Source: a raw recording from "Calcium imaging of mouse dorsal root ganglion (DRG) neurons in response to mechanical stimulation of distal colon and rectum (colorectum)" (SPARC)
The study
The authors record sensory neurons in ex vivo thoracolumbar and lumbosacral DRGs still connected to the colorectum, applying distension, fluid shear along the lining, and chemical stimuli, to characterise colorectal afferents and where they lie.

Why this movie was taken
One of many routine recordings, not chosen for what it shows. It films the T12 ganglion of mouse 20201009 (saline group; sex and age not given). The stimulus, read from the file name, is graded colorectal distension (steps from 15 to 60 mmHg); onset times are not recorded. VGLUT2 neurons express the calcium sensor GCaMP6f (brighter when calcium rises); widefield. Only a small share of a ganglion's neurons serve the colon. Left: fluorescence as deposited, reduced in size. Right: same field, aligned, showing each spot's rise over baseline relative to its surroundings (black none, white 6%), lightly smoothed in space and time; it hides whole-field changes, and focus shifts, movement or debris can light it up. Rings or crescents there during shifts are probably dust. One frame in 7 of 1225 was kept (175), so brief events may be missed. No time stamps; complete recordings in this series last about 30 to 35 s. Scale and frame rate unknown.

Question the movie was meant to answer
Do any neurons in this ganglion change calcium during colorectal distension, and if so which, when and for how long?

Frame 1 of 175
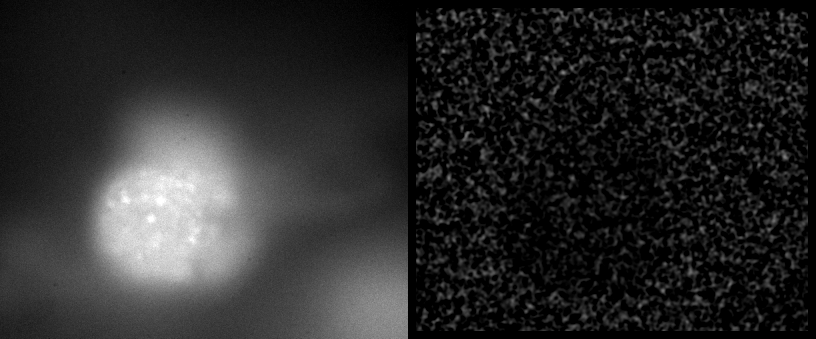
The T12 ganglion houses the cell bodies of sensory neurons whose axons run from peripheral tissue, including the colorectum, to the spinal cord. A colonic mechanosensory ending that is stretched opens mechanically gated channels and fires. If those spikes invade the soma, voltage-gated channels admit calcium, and GCaMP6f brightens within a fraction of a second, then dims as pumps and buffers clear the calcium. Graded distension therefore asks which somata belong to colonic stretch afferents and at what load they are recruited; in other work, low-threshold afferents respond to mild distension while others need noxious pressure.

The rounded glowing mass is probably the ganglion, since its bright spots are about the right relative size for neuronal somata, though without a scale this is inference. The brightest spots may be neurons with high resting calcium, strong sensor expression or simply better focus; steady brightness alone does not show firing. The blurred tissue above lies outside the focal plane, so its cells cannot be resolved.

At this moment nearly all the resolved neurons show no distinguishable calcium rise. One small point over the upper part of the focused ganglion sits about 1.4% above baseline, roughly three times the local noise, so one neuron may already be slightly active; a single frame cannot settle that. Whether distension has begun is unknown.

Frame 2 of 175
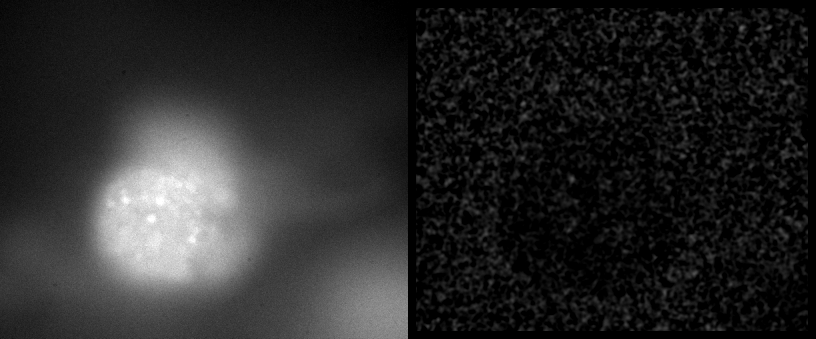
One neuron in the upper part of the ganglion may be holding a small calcium rise while the others stay at rest. The faint point there keeps its place at about 1.5% above baseline, which is the strongest rise anywhere over the focused ganglion at frame 2. Similar flecks over empty background look as bright only because the noise is larger there. It is still too small and too recent to call a firing neuron with confidence.

The speckle is weaker over the ganglion than around it, probably because brighter tissue gives proportionally less photon noise, so a modest rise in a focused soma is easier to detect there. If this recording lasts the usual 30 to 35 s, kept frames are about 0.2 s apart. In earlier lumbosacral recordings with this method, a single spike usually lifted somatic GCaMP6f by more than 3% and the signal returned to baseline in 1 to 2 s (PMC6513768). A transient should therefore span several kept frames, although out-of-focus light could shrink it toward the noise. The quiet elsewhere could mean distension has not started, or that these neurons do not respond to the current pressure.

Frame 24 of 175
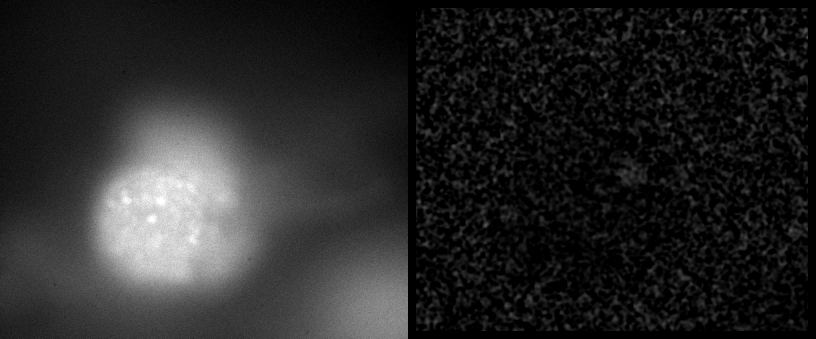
One small neuron in the upper part of the ganglion probably fires a modest burst early on. Its calcium, already slightly raised when the recording opens, climbs to a 2 to 3% peak at frames 10 to 13 and drains away by about frame 22. That is some 4 s in all at the usual recording length. The same rise appears in the raw fluorescence after motion is corrected, so it is unlikely to be noise; the cell is only a candidate because the change is small.

A broader, weaker patch on the ganglion's upper right flank builds from about frame 5, reaches roughly 1% and is still present. It is two to three somata wide and lies in blurred tissue, so it is probably a neuron out of focus. In support, a companion recording of this ganglion at another depth shows a sharply focused soma at this site whose calcium also rises.

The whole ganglion shifts by about a twentieth of a soma's width at frame 8 and stays displaced, and it moves at the same frame in the companion recording. A mechanical step, perhaps the first pressure step, is a reasonable guess. Both signals had begun slightly earlier, so neither can yet be tied to distension.

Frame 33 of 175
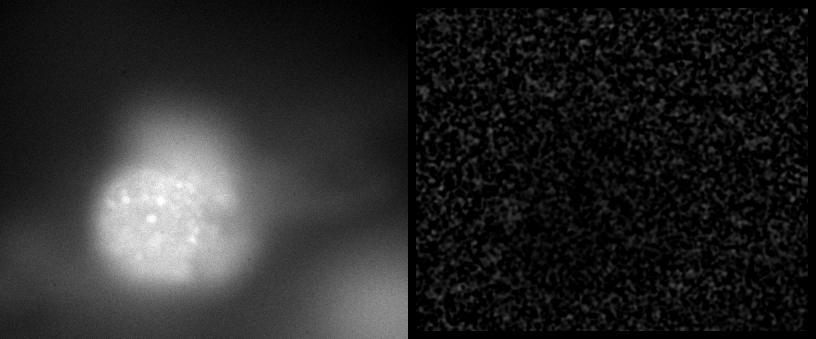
The out-of-focus neuron on the ganglion's upper right flank has returned to baseline: its signal is still near its maximum at frame 25, falls by 27 and is lost by 31. Firing probably slowed or stopped, letting pumps and buffers clear the calcium. At the usual recording length, the signal lasted about 4 to 5 s and faded in under a second or so. That fits a weak response of which only the top shows above the noise.

The whole ganglion then slides back toward its starting position at frame 32, after the patch had already gone, so that movement did not extinguish it. The ganglion was held displaced from frame 8 to 31, about 4 to 5 s, and the same return occurs at this frame in the companion recording. If the displacement marks a mild pressure step, this neuron was active for nearly the same interval, as a low-threshold afferent would be. Its signal began slightly early, however, and pressure was not logged.

No other neuron shows a distinguishable rise, and by frame 33 the ganglion again looks quiescent. Broad, strong afferent recruitment is not evident so far.

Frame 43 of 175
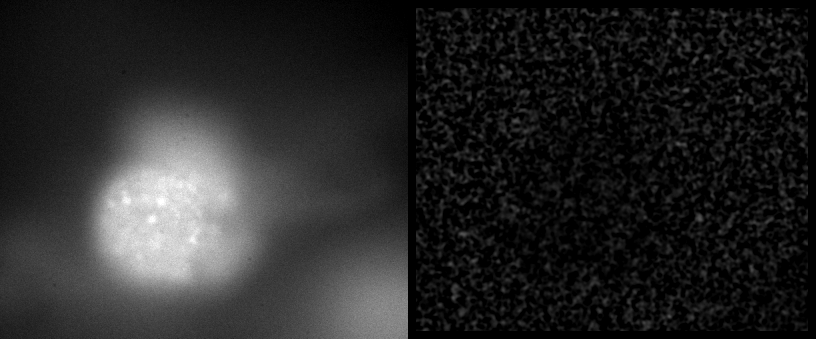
The ganglion's neurons stay at resting calcium even though the tissue is moved. Near frame 40 the whole ganglion shifts as one body by nearly a tenth of a soma's width and stays there, slightly farther than in its first displacement. The companion recording moves at nearly the same time. This may mark a second, stronger pressure step; a disturbance from the apparatus could look alike, because pressure itself is not recorded.

No clear soma-sized rise follows by frame 43, about 0.6 s later at the usual recording length. Neither earlier candidate has clearly returned, and a slight clustering of speckle beside the blurred upper tissue at frame 43 is no stronger than the flicker elsewhere. The silence during a movement is useful: simply shifting the ganglion does not light up somata here, which makes later focal rises easier to trust.

A low-threshold afferent should respond soon after an effective load, so any cell still to be recruited would need more pressure or more time. Weak firing in deeper cells could still be hidden by out-of-focus light.

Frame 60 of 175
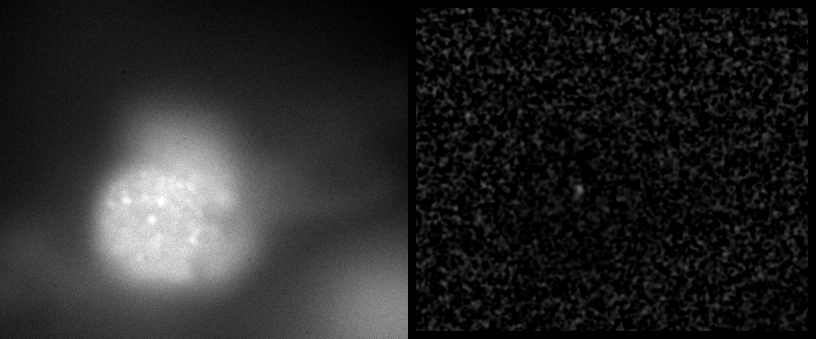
One neuron in the upper middle of the focused ganglion is starting to fire. In the raw fluorescence its calcium lifts off baseline near frame 48, creeps to about 2% by 55 and approaches 3% by 60; on the change map it becomes discernible at 57 and clear at 60. It is about the width of the focused somata and sits among them, so a single cell body fits better here than it did for the broad flank patch.

At the usual recording length, the signal has built over more than 2 s. A single spike should lift GCaMP6f faster, so the slow climb suggests calcium accumulating across repeated spikes. The ganglion holds steady in its displaced position throughout, with no jump at the onset, and neighbouring somata stay flat, so movement is a poor explanation.

The cell lies nearly two soma widths from the earliest small point, so it is a different neuron. Its rise begins roughly 1.5 s after the ganglion was displaced. Delayed recruitment by a maintained load is therefore possible, but so is spontaneous firing.

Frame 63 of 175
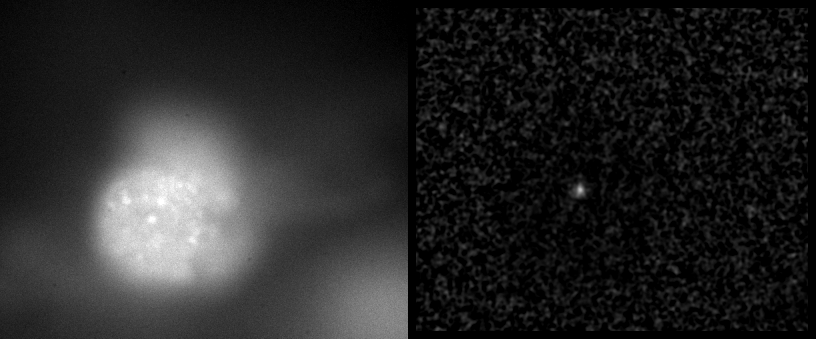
The neuron in the upper middle of the ganglion is still accumulating calcium, so it is probably firing repeatedly. Its signal strengthens through each frame from 60 to 63, about 0.6 s at the usual recording length, and stays in one place. Calcium entry with each spike therefore seems to be outpacing the pumps and buffers, and no plateau has appeared yet. This continued climb makes a neuronal response more convincing than it was at frame 60.

The focus is now compact and rounded with a faint halo, as expected from one soma whose light scatters in tissue. A shifting edge would more likely give a crescent, although the map shows only rises and would hide a matching dark side. The change of a few percent probably understates the cell's own rise, because out-of-focus light inflates its baseline.

No neighbour joins it. Such sparse recruitment would suit a single colonic afferent, but without pressure timing spontaneous firing remains possible.

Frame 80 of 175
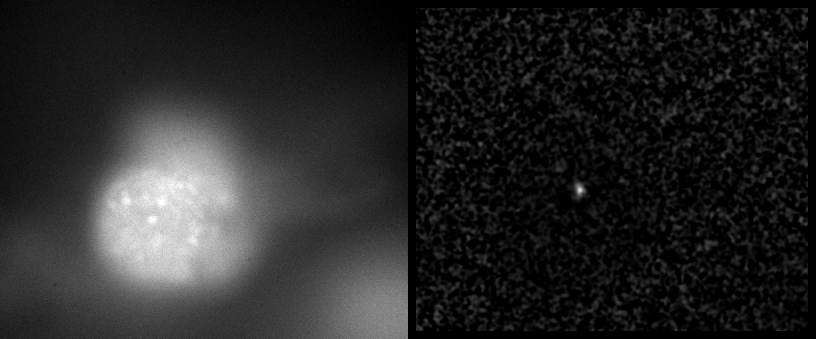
The active neuron keeps accumulating calcium to a peak, then begins a slow decline, so its firing has probably passed its maximum. In the raw fluorescence its rise reaches about 7% near frame 73 and falls to under 6% by 79 to 80; the change map saturates near the peak and makes the plateau look flatter. The rise has now lasted over 5 s at the usual recording length, far longer than one spike's transient.

Meanwhile the whole ganglion slides back at frame 65, then jumps farther than before at 73 and stays displaced. The companion recording changes at the same frames. If these displacements mark pressure steps, the neuron stayed highly active through the release and started to decline as the next, stronger step began. A slowly adapting stretch afferent that simply tracked load should do the opposite. After-discharge, adaptation or a spontaneous bout fits better.

The signal passes smoothly through both jumps and the other focused somata stay flat, so movement did not create it. One weak, diffuse patch up and to the left of this cell at frame 80 barely exceeds the speckle, so I do not count it as a second responder.

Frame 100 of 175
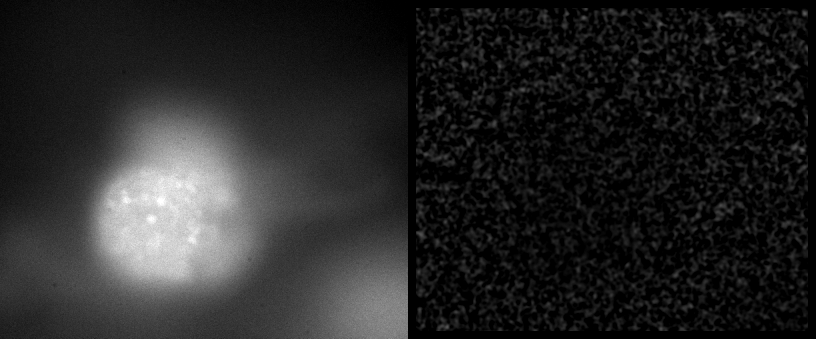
The active neuron has drained nearly back to resting calcium, so its firing has waned. Its raw signal pauses near 6% through frames 79 to 83, falls to about 3% by 91 to 93 and leaves only a trace of about 1% by 98 to 100. From the first lift-off the episode lasted roughly 50 frames, 9 to 10 s at the usual recording length. In earlier ganglion recordings, GCaMP6f usually returned to baseline within 1 to 2 s of spiking (PMC6513768), so this fall of some 3 s or more suggests firing that thinned out gradually.

The ganglion stays displaced until it slides back at frames 97 to 98. Most of the calcium had gone before then, so if the displacement reports a maintained pressure, the release did not stop the cell; adaptation or the end of a spontaneous bout is likelier.

Three displacements, lasting about 24 frames each with gaps of about 8, have now occurred. That rhythm resembles the published protocol of 5 s pressure steps (PMC6513768), although the link is inferred. No second cell responds.

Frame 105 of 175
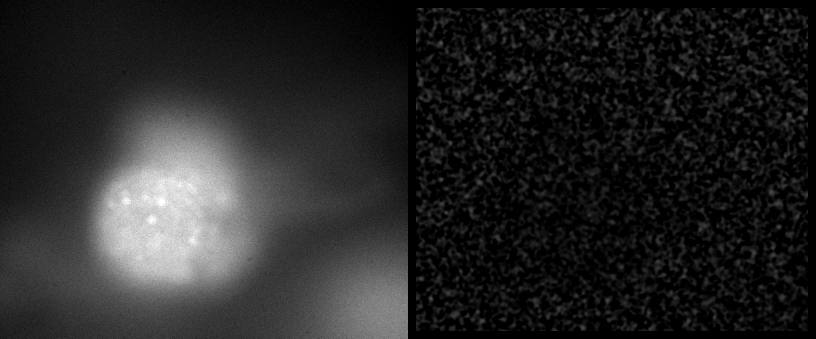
The previously active neuron clears the last of its extra calcium and the ganglion is quiet. Its residual rise falls from about 1% at frame 100 to the noise by 103 to 105, and no soma-sized rise holds its place elsewhere. The liveliest flicker lies largely outside the ganglion, where there are no resolved cell bodies, and it reshuffles from frame to frame as noise does.

This confirms a complete return to rest: pumps and buffers have caught up and firing has stopped or become very sparse, though occasional single spikes could stay hidden. The ganglion lies near its undisplaced position from 98 to 104, so this silence falls in what is probably a gap between loads.

At frame 105 the whole ganglion jolts again. If a fourth pressure step is starting, a calcium rise soon after it would favour recruitment by load, whereas continued silence would suggest this cell does not follow pressure.

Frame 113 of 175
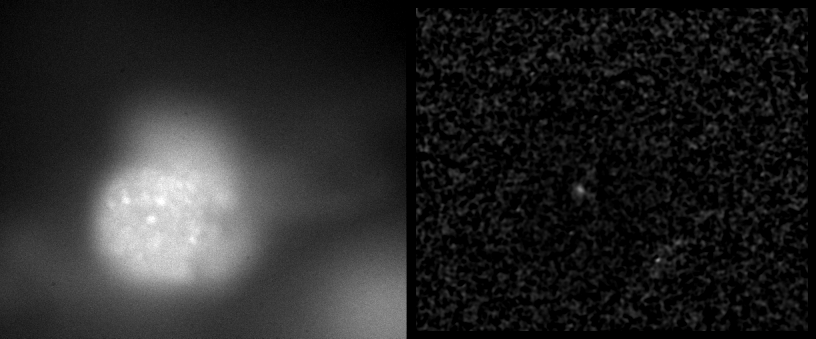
The same neuron in the upper middle of the ganglion is firing again. Its calcium lifts at frames 107 to 108, holds near 2.5% from 109 and approaches 4% by 113, about 1 s at the usual recording length. Its centre matches that of the earlier response to within a small fraction of a soma, so a neighbour is unlikely. As before, a climb over several frames suggests repeated spikes adding calcium faster than it is cleared.

The rise starts roughly half a second after the ganglion begins to jolt at frame 105. The jolts are brief and repeated, largest around 109 to 110, unlike the smooth holds before. The rise survives motion correction, so movement alone does not explain it. If the jolts mark a fourth and highest pressure step, prompt recruitment of a stretch afferent is plausible; spontaneous bursting also fits.

The oblique streak and bright point at the ganglion's lower right margin, present from about 105 onward, are probably dust: the point sits at the same place in the companion recording and appears when the tissue moves beneath it.

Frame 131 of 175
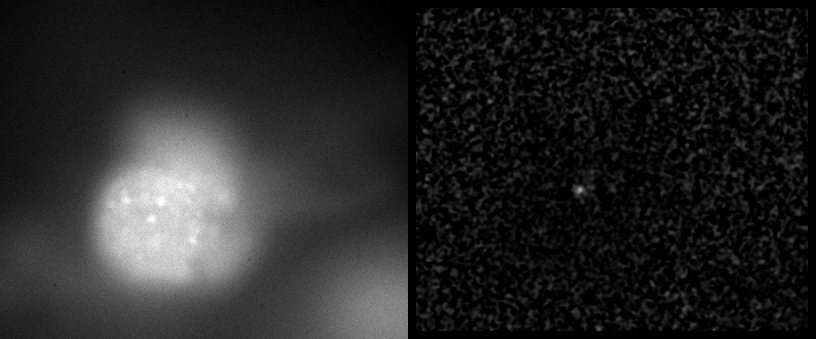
The active neuron is firing in separate bouts rather than holding the long discharge of its earlier response. Its calcium peaks near 4% at frames 114 to 115, dips to about 2% at 118 to 119, partly recovers to 3% at 121 to 122, sinks to just over 1% by 126 to 127, then climbs past 4% by 131. Its centre does not move, so one cell accounts for all three rises. Calcium never quite reaches rest between them, as expected if clusters of spikes are separated by pauses shorter than full clearance.

The ganglion keeps jolting until about frame 129 and then settles, and the strongest climb here begins just as it settles. If the jolts mark the highest pressure step, the cell fired intermittently under load and then discharged at its release. Colonic contractions could jolt the tissue and drive such bouts, but spontaneous bursting fits too. The points at the margin that fade by 131 are probably dust.

A faint, broad rise of about 1% appears up and to the right of this cell from about frame 114, strongest near 121. It lies about two soma widths away, so an out-of-focus second neuron is possible.

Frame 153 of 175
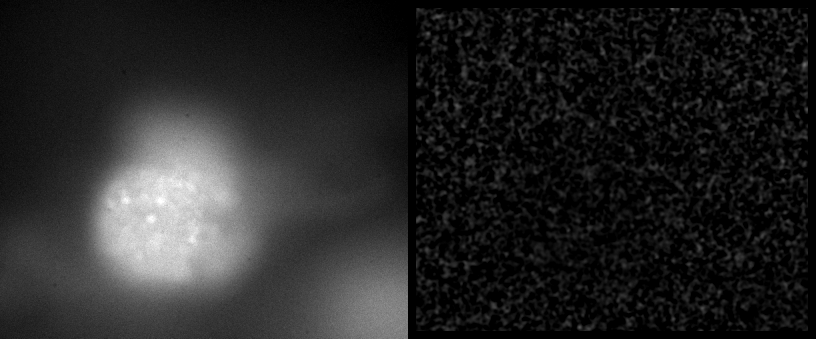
The active neuron completes its latest bout and returns close to rest, so spike-driven entry has probably stopped. Its signal peaks at about 6% at frames 133 to 134, almost as high as in the long first response, falls to half by 140 to 141 and to about 1% by 146, fading into the noise by 152. The whole bout, from about 128, spans some 4 s at the usual recording length.

This fall is about twice as quick as the long response's decline from its peak. The same soma can evidently clear calcium faster than it did then, so the first decline was probably slowed by continued firing. The ganglion lies still throughout, which rules out the earlier jolts as the source. If the jolts marked the last pressure step, the cell fired mainly at or after its release, as an off-response or after-discharge would; a spontaneous bout is also possible.

A second, much weaker focus of about 1% appears below and to the right of this cell, visible at frames 135 to 145. It lies nearly two soma widths away, so a neighbouring neuron may have been briefly active. The faint haze above the first cell also persists and could be a defocused third.

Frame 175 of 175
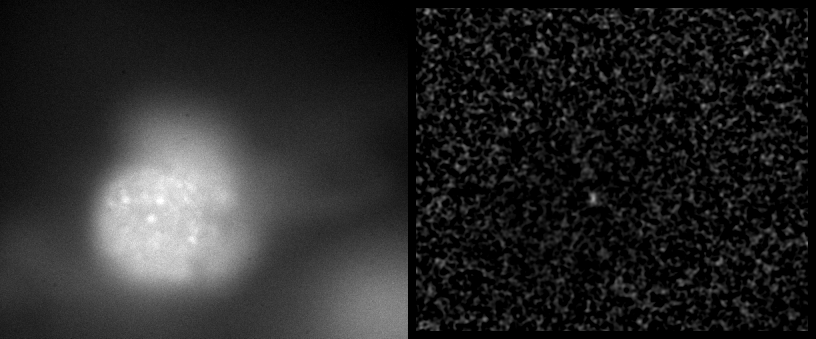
A neighbouring neuron, not the one active before, begins to fire as the recording ends. Its calcium lifts near frame 162, shows clearly by 170 and reaches about 3% at 175, still climbing after more than 2 s at the usual recording length. Its centre lies nearly two soma widths below and to the right of the earlier cell, at the site of the weak focus seen during that cell's last bout. The earlier cell stays at rest here, and the ganglion is not displaced, so this is neither renewed firing of that cell nor a shift of its image. The climb is steady in the raw fluorescence, although the map's noisier last frame may exaggerate its brightness.

The haze above the first cell strengthens slightly around 163 to 165 and remains, as a deeper active neuron might, but at about 1% it is not secure.

The new rise starts some 6 s after the ganglion's last jolts ceased. If those marked the last distension step, this firing is probably spontaneous, after-discharge or driven by colonic movement rather than by the step itself. Overall, a few closely spaced neurons are active at different times, with no sign of broad recruitment; colonic origin remains unproven.

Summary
When a colonic stretch afferent fires, spikes that invade its soma admit calcium, which GCaMP6f reports; pumps and buffers then restore rest. Most resolved T12 neurons showed no distinguishable rise. Early on, a small upper neuron was probably active (frames 1-22, 2-3%), as was an out-of-focus one on the upper right flank (about 5-28, 1%), where a companion recording at another depth shows a focused, active soma. One upper-middle soma then fired most clearly: calcium rose from about 48, peaked near 7% at 73 and fell to a trace by 98, some 9-10 s at the usual recording length. The same soma fired again at 107-127 (up to 4%) and 128-148 (6%). A neighbour nearly two soma widths away was faintly raised at 134-147 and rose from 162 to 175. The whole ganglion was also displaced during frames 8-31, 40-64 and 73-96 and jolted during 105-129, with the same boundaries in the companion recording. These are probably the four distension steps.

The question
Partly answered. At least two neurons changed calcium with reasonable certainty: the upper-middle soma (48-98, 107-127, 128-148) and its neighbour (162 to the end, no decline seen). Two early candidates are likely, and a faint haze above the main cell from about 114 is uncertain. Whether distension drove them is not settled. If the displacements are pressure steps, the flank neuron was active for about the length of the first, and the main soma re-fired within about half a second of the fourth. But the main soma lagged the second step by about 1.5 s, outlasted it, declined through the third and fired strongly as the fourth ended. The neighbour rose about 6 s after the last. Pressure was not logged, so thresholds and colonic origin remain unproven, and weak or deep responders could be missed.

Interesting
1. The ganglion's own movement may report the stimulus: four displacements of about 24 frames with 8-frame gaps resemble four 5 s steps, as used earlier (PMC6513768). I am fairly confident they are mechanical events locked to the protocol, less so that they equal pressure. Logging pressure with the camera trigger, plus a run without distension, would test this.

2. The main soma does not simply track load. Adaptation, after-discharge at release, colonic contractions or spontaneous bursting could explain it. In the companion recording the same site, defocused, stayed quiet through the first three displacements and rose around the fourth, so only that association repeats. Another cell there pulsed repeatedly, even after the last displacement, showing that activity need not follow the steps. Repeating identical steps, then blocking contractions, would separate these.

3. The main soma and its neighbour are not among the brightest resting somata, so resting brightness is a poor guide to responsiveness; it may reflect sensor expression or focus. My confidence is moderate, given the out-of-focus light. Confocal imaging with colonic retrograde tracing, then a depolarizing potassium challenge, could compare sensor level, viability and colonic identity.

